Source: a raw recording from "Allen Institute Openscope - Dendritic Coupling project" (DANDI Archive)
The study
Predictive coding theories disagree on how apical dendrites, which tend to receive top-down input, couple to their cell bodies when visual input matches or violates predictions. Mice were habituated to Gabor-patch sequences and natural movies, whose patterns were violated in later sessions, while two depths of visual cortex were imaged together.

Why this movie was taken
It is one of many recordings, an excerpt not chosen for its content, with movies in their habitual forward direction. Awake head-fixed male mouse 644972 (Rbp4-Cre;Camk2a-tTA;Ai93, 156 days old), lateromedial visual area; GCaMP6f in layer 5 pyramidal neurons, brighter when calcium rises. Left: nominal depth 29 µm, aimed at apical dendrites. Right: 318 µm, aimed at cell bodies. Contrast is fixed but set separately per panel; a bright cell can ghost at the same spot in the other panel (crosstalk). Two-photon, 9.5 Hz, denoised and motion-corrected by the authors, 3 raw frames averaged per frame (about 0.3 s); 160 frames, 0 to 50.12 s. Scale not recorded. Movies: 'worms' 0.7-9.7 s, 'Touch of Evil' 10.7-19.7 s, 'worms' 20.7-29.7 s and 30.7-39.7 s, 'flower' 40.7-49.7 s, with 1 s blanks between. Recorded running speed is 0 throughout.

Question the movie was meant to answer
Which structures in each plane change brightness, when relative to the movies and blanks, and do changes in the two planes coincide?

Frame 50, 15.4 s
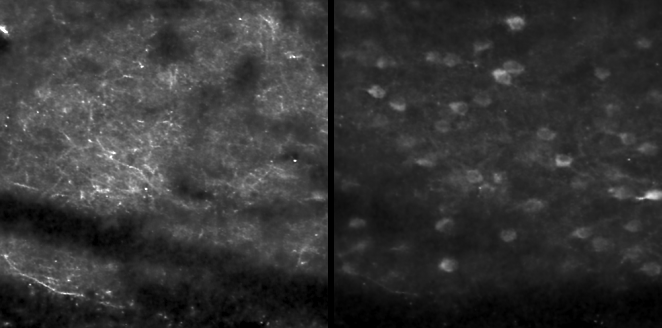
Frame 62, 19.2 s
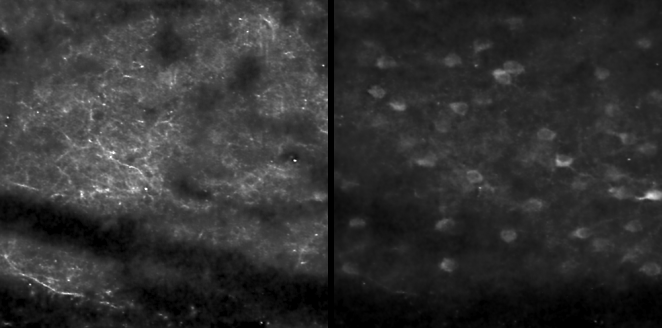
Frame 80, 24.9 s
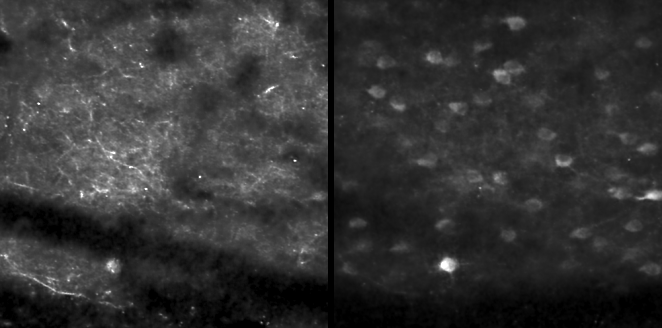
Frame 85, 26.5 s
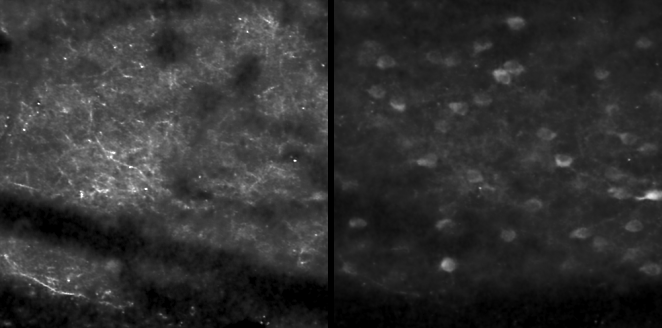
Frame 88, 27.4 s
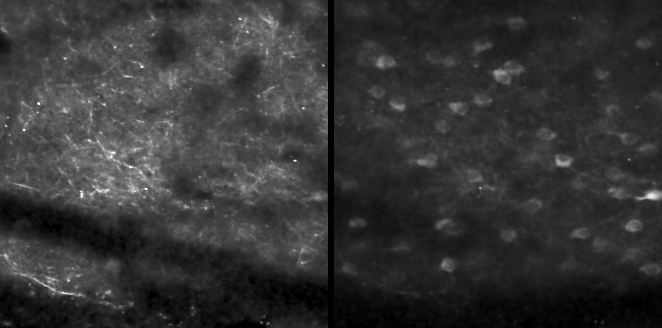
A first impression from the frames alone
The recurring upper tuft set may have a candidate soma after all, with tuft timing that varies relative to the soma. The summary says this tuft set has no consistent soma. Yet the same upper-margin soma is active at both 15.4 s and 24.9-25.5 s, when members of the set flare. The notes also report a soma near the upper margin peaking at 37.8 s, just before the 38.1 s flare; the contact sheets do not show 37.8 s, so its identity needs checking. The tuft rises about 0.6 s after soma onset at 15.4 s, before the somatic peak at 24.9 s, and while the soma falls at 38.1 s. If one neuron owns both, a variable lead and lag would suggest tuft events that are not simply passive followers of back-propagating spikes. Other work describes dendritic calcium spikes that can be triggered locally. Shared input to different neurons remains an equally open reading.

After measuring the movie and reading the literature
Candidate cell body probably does not own dendrites
A group of dendrite pieces near the brain surface flashed six times across two recordings of one mouse, but the cell body proposed as their owner flashed close in time to only two of the six, so it is probably a different neuron that was active in the same busy moments.

What could not be tested comes first: no z-stack to trace a trunk, no raw 9.5 Hz frames and no whole-session average were available, and an attempted known soma-tuft pair failed as a positive control. Ownership is therefore judged only from coincidence, in one mouse.

The claim is that a recurring group of superficial dendrite segments belongs to a layer 5 cell body near the top of the deep plane, with the dendrites leading on some occasions and lagging on others.

The flashes are real. Three segments brighten together at 15.4-15.8, 24.9-25.2 and 38.1-38.5 s, although one of them, D, has different relative sizes and may be another neuron. The candidate soma peaks at 15.8 and 25.5 s. The soma bright at 37.8 s is a different cell, and the candidate is flat then. This meets one of the first reader's own conditions for refutation.

The dendrites rise 0.2-0.3 s after the soma at 15 s and 0.3 s before it at 25 s. At 25 s the soma's ghost, inside the superficial image, also peaks after the dendrites. Each offset is about one averaged frame of denoised data, so processing could have altered it, and published peaks within traced neurons scatter with an SD of 0.28 s (PMC6974354).

In another recording six days later, a matching set fires at 0, 8.2 and 32.5 s. The registered soma peaks once, at 6.9 s, and is flat at 0 and 32.5 s. Across both, the soma is within two frames of 2 of 6 flares, or 2 of 5 without the flare cut by the clip start. Registration is good, but the identity of thin branches is inferred.

Several measurements speak for some relation. The candidate ranks first of 96 deep spots here, and with lags to five frames second of 101 in the other movie. Five somata match two of three flares where 1.2 are expected (P=0.007; 0.056 if somatic synchrony is kept), so pure chance is a poor account of the group. A 2 s rule would raise the count to 3 of 6.

The best reading is that the segments belong to an unseen neuron, and that the candidate is another cell active at the same busy moments. Shared drive is plausible but untested. In traced cells almost every tuft event appears in the soma, so three large flares over a flat soma argue against ownership; a local tuft spike is not excluded. The record as read does not report the pair, and searches found no project paper. Nothing new is established.

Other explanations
1. Same neuron with locally triggered tuft spikes (about 6%). For: 2 of 3 events here within about 0.3 s, best deep correlate here, and a loose 2 s window counts 3 of 6. Against: large tuft events with a flat soma at 38.5 s here and at 0 and 32.5 s on the other day; in PMC6974354 almost all tuft events are visible in the soma.
2. Different neurons sharing network or stimulus drive (included in the best explanation; the favoured reason for the coincidences). For: excess of coincident somata (5 against 1.2, P=0.007); many cells active at 15 and 25 s. Against: reduced to P=0.056 once somatic synchrony is kept, and absent at 38.5 s. Stimulus locking was not tested.
3. Different neurons by pure chance. Not excluded for this one pair after selection, but the excess in (2) speaks against it for the group.
4. Another visible soma is the owner (about 5%). (97,58) peaks at 15.4 and 24.9 s, half-rise 14.89 and 24.60 s, before the tuft; a loose rise measure even scores 27, 70 and 8 SD at all three events, though at 38.5 s this is a slow drift of a few units. Against: it peaks at 41.6 s without the set, and in rec_15984467 at 6.3, 12.3 and 34.7 s, not with the flares. There the loose measure names other spots, (109,8) and (88,257). (112,264) peaks at 14.8, 25.5 and 34.7 s: poor match.
5. Crosstalk or other artefact makes the tuft flashes (about 1%). Against: thin branch shapes, and the deep panel at the same spots gives r 0.02-0.33; ghosts are soma-shaped and in register.
6. Processing makes the timing difference. Denoising plus 3-frame averaging could shift or smear each offset, since each is about one frame; the same-panel ghost argues against it at 25 s only. It is unlikely to erase an event the size of the soma's others at 38.5 s.

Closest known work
PMC6974354 (opened in passages), the nearest: semi-simultaneous GCaMP6s imaging of soma, trunk and tuft of single V1 layer 5 neurons. Tuft events are tuft-wide, under 3% branch-specific; almost all are seen in the soma, while about 39% of somatic events are missing in the tuft. Intervals between coincident peaks have mean about 0 and SD 0.28 s, with extremes of 1 s. Same: awake visual cortex, L5, soma-tuft comparison. Differs: their compartments belong to one known neuron; here ownership is unknown, the area is LM and the indicator GCaMP6f. Left as new: nothing established, because offsets of about 0.3 s are within their scatter and the pairing fails.
PMC10860604 (opened in passages): tracks somata and tufts over days, not paired by neuron.
PMC10192216 (not opened; abstract only): dataset comparing somata and apical dendrites.
PMC13537764 (not opened; abstract only): tuft against somatic encoding in frontal L5 neurons.

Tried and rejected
Searched 96 (main) and 102 (rec_15984467) automatically detected deep spots for one rising at every tuft event. The loose measure gives candidates in each movie, (97,58) and weak ones here, (109,8) and (88,257) there, but none is the same in both. Tested (97,58), (112,264) and (148,45) as owners: poor timing matches. Changed the coincidence window from 1 to 4 frames: the excess of two-hit somata persists with independent shifts (P 0.0016-0.028) and with a common shift is 0.019-0.11, so the earlier phrase 'chance overlap' was too strong. A count of tuft spots with a soma rising at every event over five movies gave 28-87%: the loose window makes it uninterpretable, not used. The positive control failed: right-edge soma and segment (202,234) both rise near 40 s, but the tuft transient at 44.1 s met no clear new rise on the bright soma; so no known soma-tuft pair validates the matching, and only soma ghosts (r 0.89-0.91 at zero lag) validate simultaneity; their lag profile is slightly skewed (r 0.81-0.84 at one frame ghost-early against 0.70-0.75 late for three cells), so subframe offsets are unsafe. rec_15984346: no clear flare of the set, uninformative. rec_15984508 and rec_15983930 were used only in a check.

